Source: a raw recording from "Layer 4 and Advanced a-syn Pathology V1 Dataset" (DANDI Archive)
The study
The authors injected alpha-synuclein preformed fibrils, which seed Lewy-like aggregates, into mouse primary visual cortex (V1) and imaged neuronal calcium there in living mice months later.

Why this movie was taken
It is one of many runs collected to follow V1 activity, with and without visual stimulation. This is a stimulation run (labelled DG, read as drifting gratings) in Scnn1a-Cre:GCaMP8s mouse 1778, 5 months after injection; whether it received fibrils or was a control is not stated. Stimulus times are not stored. Two-photon imaging of GCaMP8s, targeted mainly to layer 4 excitatory neurons; it brightens when they fire and does not label aggregates. Left: fluorescence, fixed contrast. Right: same field, dF/F against each pixel's 30th percentile in this clip, black 0% to white +114%; fine speckle is noise and embossed edges are tissue motion. Recorded at 10 Hz; 4 raw frames averaged per movie frame (0.4 s), 150 frames, 0 to 59.6 s, an excerpt (raw frames 196-795 of 1500). Frames rigidly aligned (largest shift 2 px) and smoothed; bleaching not corrected. Scale not recorded; the picture may be rotated or mirrored.

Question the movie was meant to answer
Which cells in this field change in calcium signal during the run, when, and are the changes shared or separate between cells?

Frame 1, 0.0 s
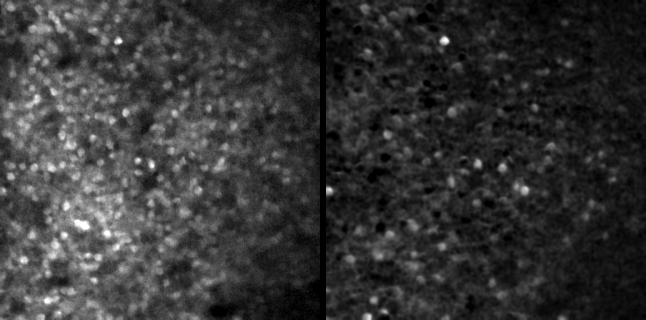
These are mostly layer 4 excitatory neurons of mouse V1, small and densely packed cells that take visual input from the thalamus and pass it on within the cortical column. When one fires, voltage-gated channels let calcium in; GCaMP8s binds it and brightens, then fades as calcium is pumped out, so each soma reports its recent spiking. In mouse V1 generally, neighbouring cells prefer different grating orientations in a salt-and-pepper mix, so a grating should recruit scattered subsets, while arousal or running tends to shift many cells together. The run can separate shared from private activity, but with no stimulus times and the mouse's fibril status unstated, it cannot by itself tie events to gratings or to synuclein pathology.

At the start the network is sparsely active. A few dozen somata stand above their own baselines, one very strongly, and they lie scattered among quiet neighbours rather than in one patch, which suggests separate drive. Other somata sit at or below their baseline and are probably silent now but active later. The grey haze between somata is probably neuropil, only modestly raised. Resting fluorescence is uneven, likely from expression or optics, so a bright cell is not necessarily a firing one.

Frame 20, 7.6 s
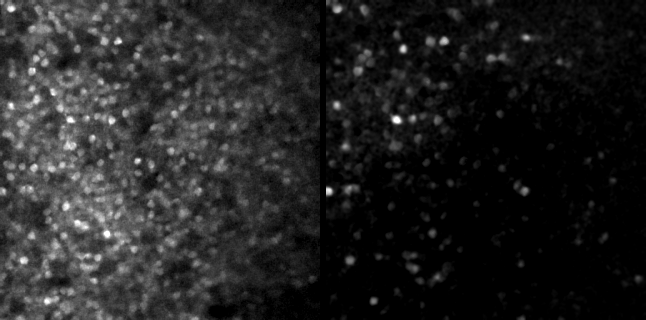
Two kinds of signal now separate: individual neurons firing on their own schedules, and a slower rise and fall shared by the tissue between them. One soma near the top, already active at the start, stays high throughout, and its neighbour joins it by 4.0 s. Further down, one cell is strongly raised from 2.4 to 5.2 s; by 6.4 s a cell just beside it has become the brighter of the two. Adjacent neurons therefore did not fire in step, as expected if they receive different inputs or prefer different stimuli.

The shared haze sinks by 2.4 s, swells around 4.0 s, then falls below baseline across most of the field by 7.6 s, persisting mainly in the upper left, where active somata are also concentrated. It could reflect pooled axonal and dendritic activity following arousal or visual input, but a change in focal depth could produce the same effect, especially as embossed edges betray tissue motion at 4.0 and 6.4 s.

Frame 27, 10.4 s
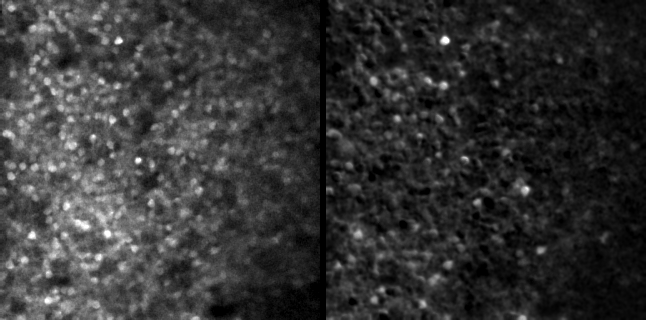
The active set is turning over: neurons that were driven in the upper left at 7.6 s quiet down one by one while a few others take their place. The most strongly raised soma there fades slowly from about 8.0 s to roughly half its height by 9.6 s and then holds, too slow and incomplete for clearance after a single burst, so its firing probably tapered rather than stopped. Near the top, one soma stays high to 10.4 s while its immediate neighbours drop, so their decline is not simply a field-wide loss of signal. Near the middle, another cell brightens by 8.8 s and is fading by 9.6 s, probably after a short burst. A small group in the upper left rises between 10.0 and 10.4 s.

The shared haze returns at 8.4 to 8.8 s, sinks at 9.2 to 9.6 s and partly recovers, without a matching recruitment of somata. Arousal-related neuropil input is possible, but tissue movement is a strong rival: at 10.4 s many cells appear as crescents paired with dark gaps, so those are not reliable evidence of firing.

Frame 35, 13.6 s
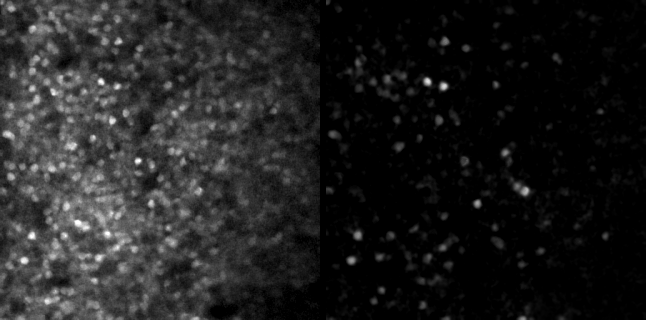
A new, scattered set of neurons fires from about 10.8 s, and most then quiet down as the shared signal collapses. Two nearby somata in the upper left strengthen by 10.8 s and are still high at 13.6 s. Two cells near the middle peak around 11.6 to 12.4 s, then weaken. GCaMP8s signals typically fall within about a second of spiking, so the longer elevations probably reflect continued firing. The timing overlaps but is not uniform: the persistently active soma near the top drops by 11.6 s as others climb, a lower-left cell rises after its neighbour, and one cell at the far right is raised only briefly around 12.0 to 12.4 s. A common visual drive with differing cell tuning would fit, but is unproven.

The haze falls sharply by 13.2 s and is below baseline nearly everywhere at 13.6 s, leaving many modestly raised somata. With little embossing then, reduced neuropil activity is plausible, though a focal shift remains possible. Because neuropil light contaminates somata, part of their joint fading may not be reduced spiking.

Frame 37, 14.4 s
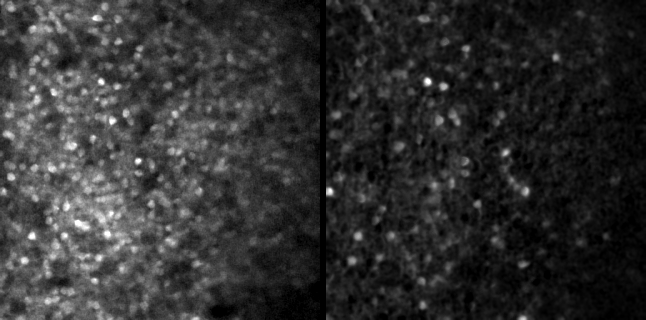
The shared signal recovers and most active neurons brighten with it, while a minority fall against it. The haze climbs back above baseline across nearly the whole field by 14.4 s, strongest on the left and centre, and about twice as many somata stand clear of their surroundings as at 13.6 s. One of the upper-left pair climbs back to full strength while its partner slips slightly, and a cell below the middle that peaked at 12.0 s is still dimming. Neuropil contamination would have lifted those two, so their fading probably reflects slowed firing and calcium clearance, unless they left the focal plane. Conversely, part of the general brightening is probably neuropil light rather than spiking.

The clearest new spiking is in a soma at the extreme left edge, which climbs in both steps to become one of the strongest, and a small pair beside an already active upper-middle cell strengthens.

The haze may be axonal and dendritic input that recruits few of these cells, with dark, soma-sized gaps marking quiet ones. However, embossed edges have returned, so a focal shift remains a strong alternative.

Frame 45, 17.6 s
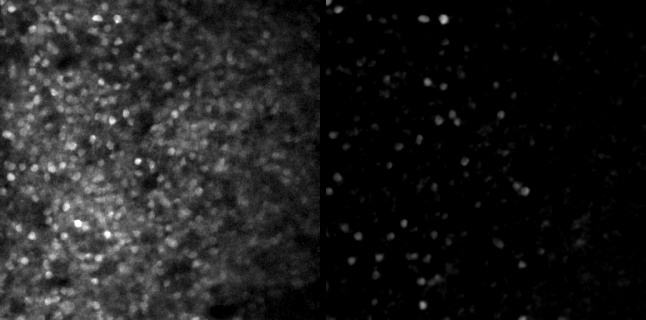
The layer 4 neurons hand over activity in a staggered sequence while the shared signal holds, then collapses. By 15.6 s several lower-left cells strengthen and an upper-middle cluster brightens. A close neighbour of the lower-left cells peaks later, around 16.0 to 16.4 s, so even neighbours recruited during the same period keep separate timing. The extreme left-edge soma, very strong through 16.0 s, fades to weak by 17.6 s, probably as spiking slowed and calcium was cleared.

The haze thins from 16.4 s and falls below baseline almost everywhere between 17.2 and 17.6 s, the third such collapse after 7.6 and 13.6 s. Two somata near the top edge oppose it, becoming the strongest cells by 17.6 s, so their rise is unlikely to be neuropil contamination. Repeated collapses could follow brain state or stimulus timing, but embossing vanishes as the haze drops, keeping a focal shift plausible. The zero cutoff also exaggerates the change: raw fluorescence dims only modestly.

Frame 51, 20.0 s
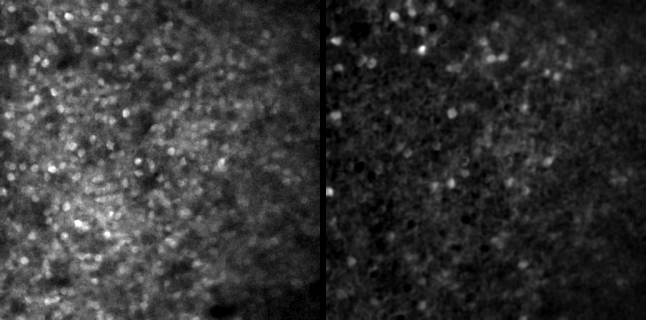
The layer 4 network falls to its quietest point yet, then restarts with a largely different set of neurons. The collapse seen at 17.6 s bottoms out at 18.4 s, when scattered somata have dimmed together almost to baseline, probably through calcium clearance plus loss of shared neuropil light. One of the two somata near the top edge outlasts the rest but is gone by 19.6 s.

Recovery begins in individual cells. At 19.2 s one member of an upper pair right of centre brightens while the haze is still below baseline; its partner catches up by 20.0 s. A soma near the top and one at the left edge become strong by 19.6 to 20.0 s. These early rises are hard to blame on neuropil contamination and probably mark new spiking.

The haze then returns field-wide by 20.0 s, with dark, soma-sized gaps where many cells stay silent. A new grating or arousal could drive this sequence, but a focal shift may add to the haze.

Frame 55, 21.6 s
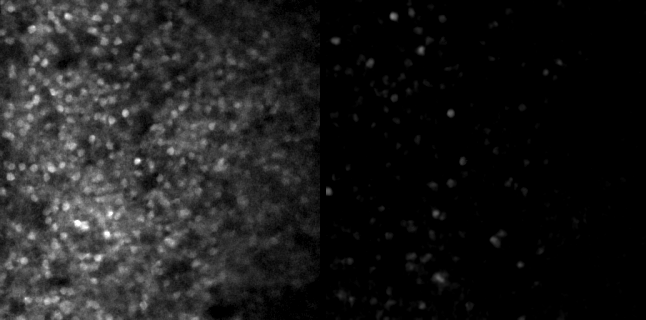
The layer 4 network loses its shared signal a fourth time, less than two seconds after regaining it, and most of the neurons that restarted activity fade with it. The haze holds through 20.4 s, drops sharply by 20.8 s, and is below baseline nearly everywhere at 21.6 s. The upper pair right of centre dims stepwise, and the strong left-edge soma falls too, as expected if firing slowed and calcium cleared, though lost neuropil light deepens these declines.

A few neurons keep their own course. One upper-middle soma and one near the top dim but still stand out, probably through continued weaker spiking. Below the middle, a small cluster emerges by 20.8 s and persists, while another patch farther down stands out at 21.6 s; rising neuropil cannot explain either.

The last three collapses begin to look regular: the field was low at 13.6 s, again from 17.6 s, and now at 21.6 s, about 4 s apart. That would suit a repeating stimulus cycle, although three in a row is little evidence and the dip around 9.2 to 9.6 s also fits. Ridged motion edges at 20.4 and 21.2 s vanish by 21.6 s, so a focal shift remains plausible.

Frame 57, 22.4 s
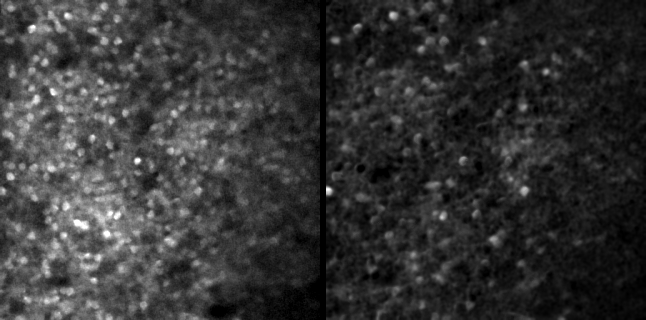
Shared activity rebuilds across the layer 4 network while individual neurons trade places beneath it. The haze is faint at 22.0 s and above baseline nearly everywhere by 22.4 s, strongest in the upper left and in a patch right of centre. That patchiness could reflect local axonal and dendritic input, but crescent-shaped cell edges reappear with it, so a focal shift could again contribute.

The clearest new spiking is probably in a soma right of centre, which brightens in both steps, and in the left-edge soma, which rebounds sharply by 22.4 s after fading. Below the middle, two touching neurons swap dominance: one leads at 21.6 s, both are raised at 22.0 s, and the neighbour leads by 22.4 s. The upper-middle soma that had outlasted the last collapse fades away as the haze rises, probably because firing stopped and calcium cleared. The soma near the top stays high throughout.

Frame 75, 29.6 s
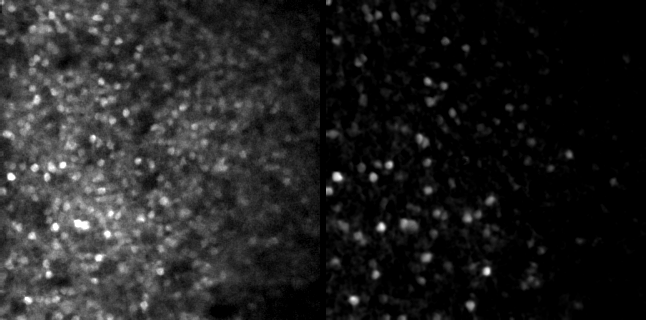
The layer 4 network recruits its broadest set of neurons yet, then narrows to a few persistently active cells plus some newcomers. At 23.6 s haze and many somata are raised together, including a small group at the far right. By 24.8 s the haze has thinned sharply, yet many of these cells still stand out, so their signals are not just neuropil light.

Several neurons then stay raised while the haze peaks at 25.6 s, thins at 26.4 to 26.8 s and peaks again at 28.0 s, probably by continued firing. A lower-left soma is high from 24.8 to 29.6 s, and its neighbour fades and returns by 28.4 s. An upper-middle cell is strong from 26.0 to 28.4 s, then weakens. At the left edge, a second soma outlasts the one active earlier.

A lower cell climbs from 27.6 to 28.8 s and, with a left-middle cluster, keeps its height as the haze collapses at 29.6 s, so these are probably firing neurons uncovered by the falling haze; the far right falls nearly silent. At 28.4 s the haze is up while most active somata look round, which weakens the focal-shift explanation for that rise without excluding it.

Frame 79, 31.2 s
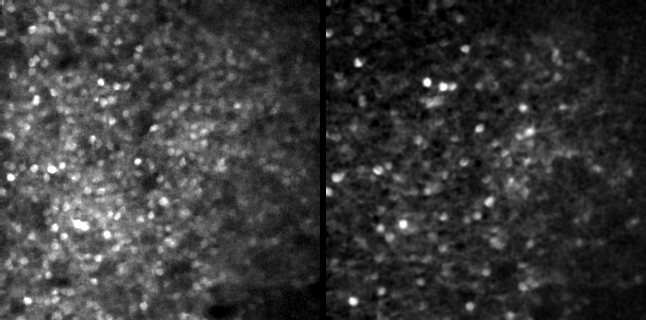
The layer 4 network swaps one active set for another as the shared signal rebuilds, and one local group rises nearly together. In the upper-middle group, one soma strengthens by 30.4 s and two touching neighbours follow by 30.8 s, the right-hand one less strongly; all three are high at 31.2 s. The first two are the same pair that rose together around 10.8 s, so their joint firing has now repeated. Common input or similar tuning could explain it, though the short lag means they are not in strict step. In a touching lower-left pair, by contrast, the two cells keep unrelated time courses: one climbs while its partner fades.

The haze returns most strongly right of centre, where it was also patchy at 22.4 s, and several somata brighten within that patch from 30.8 s. This suggests locally concentrated input plus new spiking, although some cells now look ring-like or smeared, so a focal shift may contribute.

The lower cell that was bright at 29.6 s and a nearby soma below the middle fade despite the rising haze, probably because their firing slowed and calcium cleared.

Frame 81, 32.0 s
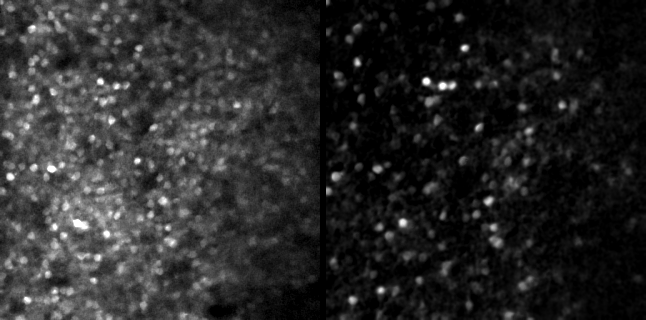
The shared signal thins across the layer 4 network without disappearing, easing by 31.6 s and standing only slightly above baseline over much of the field by 32.0 s. More somata stand clear of their surroundings at 31.6 s than at any earlier moment. The left and middle upper-middle neurons stay strong throughout; the right-hand one peaks at 31.6 s and then eases. Lost neuropil light should have dimmed them, so their elevation probably reflects continued firing.

The patch right of centre loses most of its diffuse signal, leaving separate, modestly raised somata. This suggests that neuropil light supplied much of its earlier strength, over weaker activity in the cells themselves; two of its brighter somata also fade.

A few neurons rise against the fading haze, probably from new spiking: one farther right is clear by 31.6 s and holds, and a small soma beside a raised cluster below the middle brightens stepwise. Near the lower left, one cell fades as a nearby one strengthens, another private exchange. Streaking and ridged edges fade along with the haze, so a focal shift remains possible.

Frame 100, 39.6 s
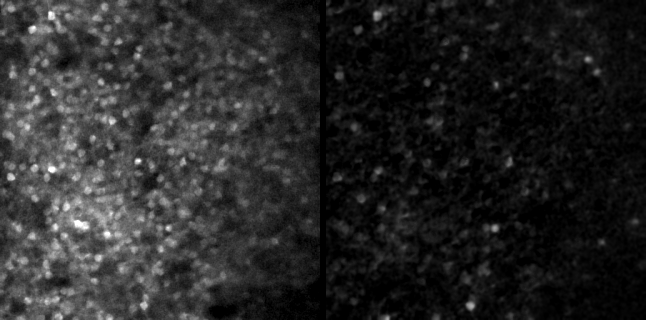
The layer 4 network winds down from broad activity through two shared troughs, then partly recovers with few neurons strongly active. The haze collapses at 33.6 to 34.0 s, about 4 s after the low at 29.6 s, returns by 34.8 s, and collapses again at 37.6 to 38.4 s, so the roughly 4 s spacing recurs. The upper-middle trio weakens by 34.0 s, but only its left member rebounds fully, from 34.8 s. That soma stays high at 37.2 s and fades by 39.6 s, so the trio's earlier joint rise did not mean lasting common drive. A lower neuron becomes strong again by 33.2 s, is high at 34.4 s, then declines stepwise, too slowly for GCaMP8s decay alone, so its spiking probably tapered off.

The haze is up and smooth at 34.4 s, without motion edges, which favours real neuropil activity then. The trough at 38.4 s is almost as deep as the one at 18.4 s, with nearly everything below baseline. Cells remain sharp in the fluorescence, arguing against gross defocus, though a small focal or brightness change remains possible. A soma below the middle, one near the bottom and a far-right pair stay detectable through the trough and remain raised at 39.6 s, while a soma near the top newly brightens, probably from fresh spiking.

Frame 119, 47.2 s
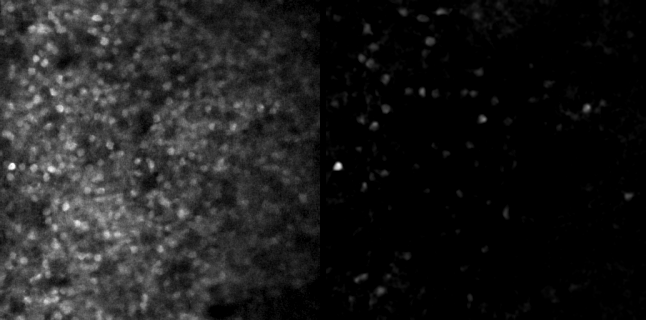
The layer 4 network falls nearly silent above its baselines, then restarts through individual neurons before the shared signal returns. At 40.8 s a touching left-middle pair and a nearby soma are strong, and a bottom neuron is joined by its neighbour. By 42.0 s the haze has collapsed, again about 4 s after the last trough, but these cells remain visible, so their signals are not just neuropil light. The left-middle cells then fade by 44.8 s, while the bottom neuron, rising once more at 43.6 s, dims gradually to near baseline by 46.0 s. Ridged edges at 43.2 s mark tissue motion rather than broad recruitment.

At 46.0 s almost no soma is raised and the shared trough is the deepest of the run so far. Lower network drive is plausible, but uncorrected bleaching or a focal shift may contribute; cells remain visible in the fluorescence.

A left-edge soma that had stayed close to baseline until now, and is not one of the two active there earlier, is faint at 46.0 s and surges by 47.2 s, probably from strong new spiking. Scattered cells join it, mainly in the upper half, while the haze stays low, suggesting selective recruitment, whether by a grating or internal activity.

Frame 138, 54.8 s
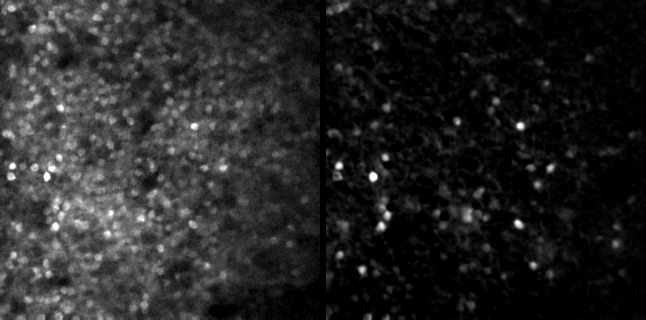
The layer 4 network rebuilds from its trough cell by cell, with shared activity returning only later. The newly active left-edge soma stays strongly raised through 53.6 s, too long for GCaMP8s decay after one burst, so it probably kept firing. A second soma to its right switches on by 49.6 s and remains among the strongest to the end. A lower-left cell and another below the middle become strong by 51.2 s; the first fades by 54.8 s while the second persists.

The resting pattern of the tissue also changes. From about 48 s many somata sit dimmer, and others brighter, than at any time in the preceding 12 s, and even little-active areas look slightly different. A small lasting shift in depth may therefore have swapped some cells, so not every newcomer is proof of spiking.

The haze climbs by 51.2 s and spreads across the field at 52.4 s around dark, soma-sized gaps and round active cells, as neuropil input would, and this rebound means bleaching alone cannot explain the 46.0 s trough. The haze collapses at 53.6 s yet many somata stay raised, so their signals are not just neuropil light.

By 54.8 s the haze partly returns. A soma right of centre, a touching lower-left pair and a second left-edge cell brighten sharply, probably from new spiking.

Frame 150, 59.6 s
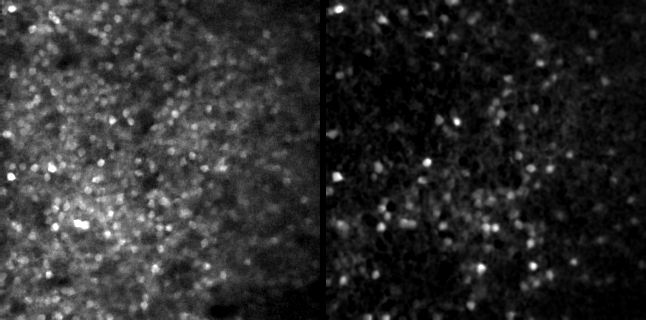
The layer 4 network goes through one more shared rise and collapse, then rebuilds with a partly new set of neurons. The haze fills the field at 55.6 s around round somata and dark gaps, and is gone by 56.4 s. Many cells remain raised, and an upper-middle soma brightens as the haze disappears, probably from brief spiking, since it weakens by 57.2 s. The second left soma and the one right of centre fade stepwise, as expected if firing tapered off.

From 58.0 s the haze returns unevenly, ending strongest centrally and to the right. A middle soma switches on sharply and stays high, a neighbour below it climbs stepwise, and a diffuse lower patch resolves into a strong soma. A touching pair joins by 59.6 s. At the left edge, one cell fades as the one below it takes over.

Across the run, recurrent shared activity coexists with separately timed firing. The shared part contains a regular 4.0 s rhythm, about 11% of fluorescence from mean peak to mean trough and in the expected direction in 12 of 15 cycles, as a repeating grating would produce. Stimulus times would be needed to prove it. Arousal and movement probably add the irregular changes, and stimulus-evoked movement or focal shifts could mimic part of the rhythm.

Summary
Layer 4 excitatory neurons receive visual input from the thalamus and pass it up the cortical column. Their spikes admit calcium, which GCaMP8s reports soma by soma. Over the minute, this network combined a shared signal in the tissue with changing, scattered sets of active neurons. The shared haze rose and collapsed with a recurring period of 4.0 s: lows fell at 13.6, 17.6 to 19.2, 21.6, 29.6, 34.0, 37.6 to 38.4, 42.0, 46.0, 50.0 and 53.6 s, with irregular dips such as 7.6 and 56.4 s superimposed. Individual somata often followed their own course: the upper-middle trio stayed raised as the haze thinned at 32.0 s, while touching neighbours exchanged dominance at 21.6 to 22.4 s. Activity was broad around 23.6 and 31.6 s, then declined to the deepest trough at 46.0 s. A previously quiet left-edge soma surged by 47.2 s, others joined, and the haze returned by 52.4 s. From about 48 s the resting pattern of cells also changed, so a small depth shift may have contributed to the later turnover. A partly new set was active at 59.6 s.

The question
The movie answers this partly. Many scattered neurons change, including a left-edge soma active until about 36 s (0.0, 14.4, 22.4 s), its later neighbours (from 25 and from 47 s), the upper-middle trio (30.4 to 32.0 s) and the middle, lower and left-edge cells raised at 59.6 s. Changes are both shared and separate. The haze rises or falls across most of the field, whereas somata that stay raised or brighten as it falls (17.6, 32.0, 53.6 s) show private timing. After local haze is removed, the typical pair of cells is uncorrelated, and cells close together are hardly more alike than distant ones apart from a few touching pairs. The 4.0 s rhythm probably follows the gratings: the same rhythm is the strongest one in another grating run of this mouse and in one of two grating runs from other mice, and in neither spontaneous run examined. Counted from each recording's first frame, it peaks within about half a second in the three runs. Its size scales with local tissue brightness, so screen light leaking into the detector is unlikely to be its main source. Stimulus-evoked movement, focal change or scattered light could still contribute, since a dark, vessel-like area shows it too. Without stimulus times, which cells prefer which orientation cannot be identified; fibril effects cannot be judged either.

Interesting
First, the shared signal is probably paced by the stimulus while most strong somatic events are not. In layer 2/3 of V1, neuropil responds to gratings more reliably than nearby somata [PMC5519560], so broad synaptic or axonal input that recruits few somata would fit. Confidence is moderate; stimulus timestamps, pupil and running records, plus a calcium-independent label to track focus, would test it.

Second, neighbours sometimes alternate and sometimes rise together. The left and middle upper-middle cells rose nearly together around 10.8 and again around 31 s and correlate strongly over the run (r about 0.9), whereas a touching lower-left pair is uncorrelated. This could reflect mixed tuning alongside occasional pairs with common input. Confidence is high for differing timing, low for shared input; repeated timed gratings and paired recordings would test it.

Third, that touching lower-left pair is among the brightest in raw fluorescence, yet its two cells differ: one is strongly raised for much of 23 to 33 s, the other never far above its own baseline, and both dim after about 48 s. High expression, sustained firing that lifts the baseline, or elevated resting calcium could explain the brightness, and a depth shift the late dimming. Calcium-independent expression measurements, targeted electrophysiology and later phospho-synuclein staining of the same cells would help.

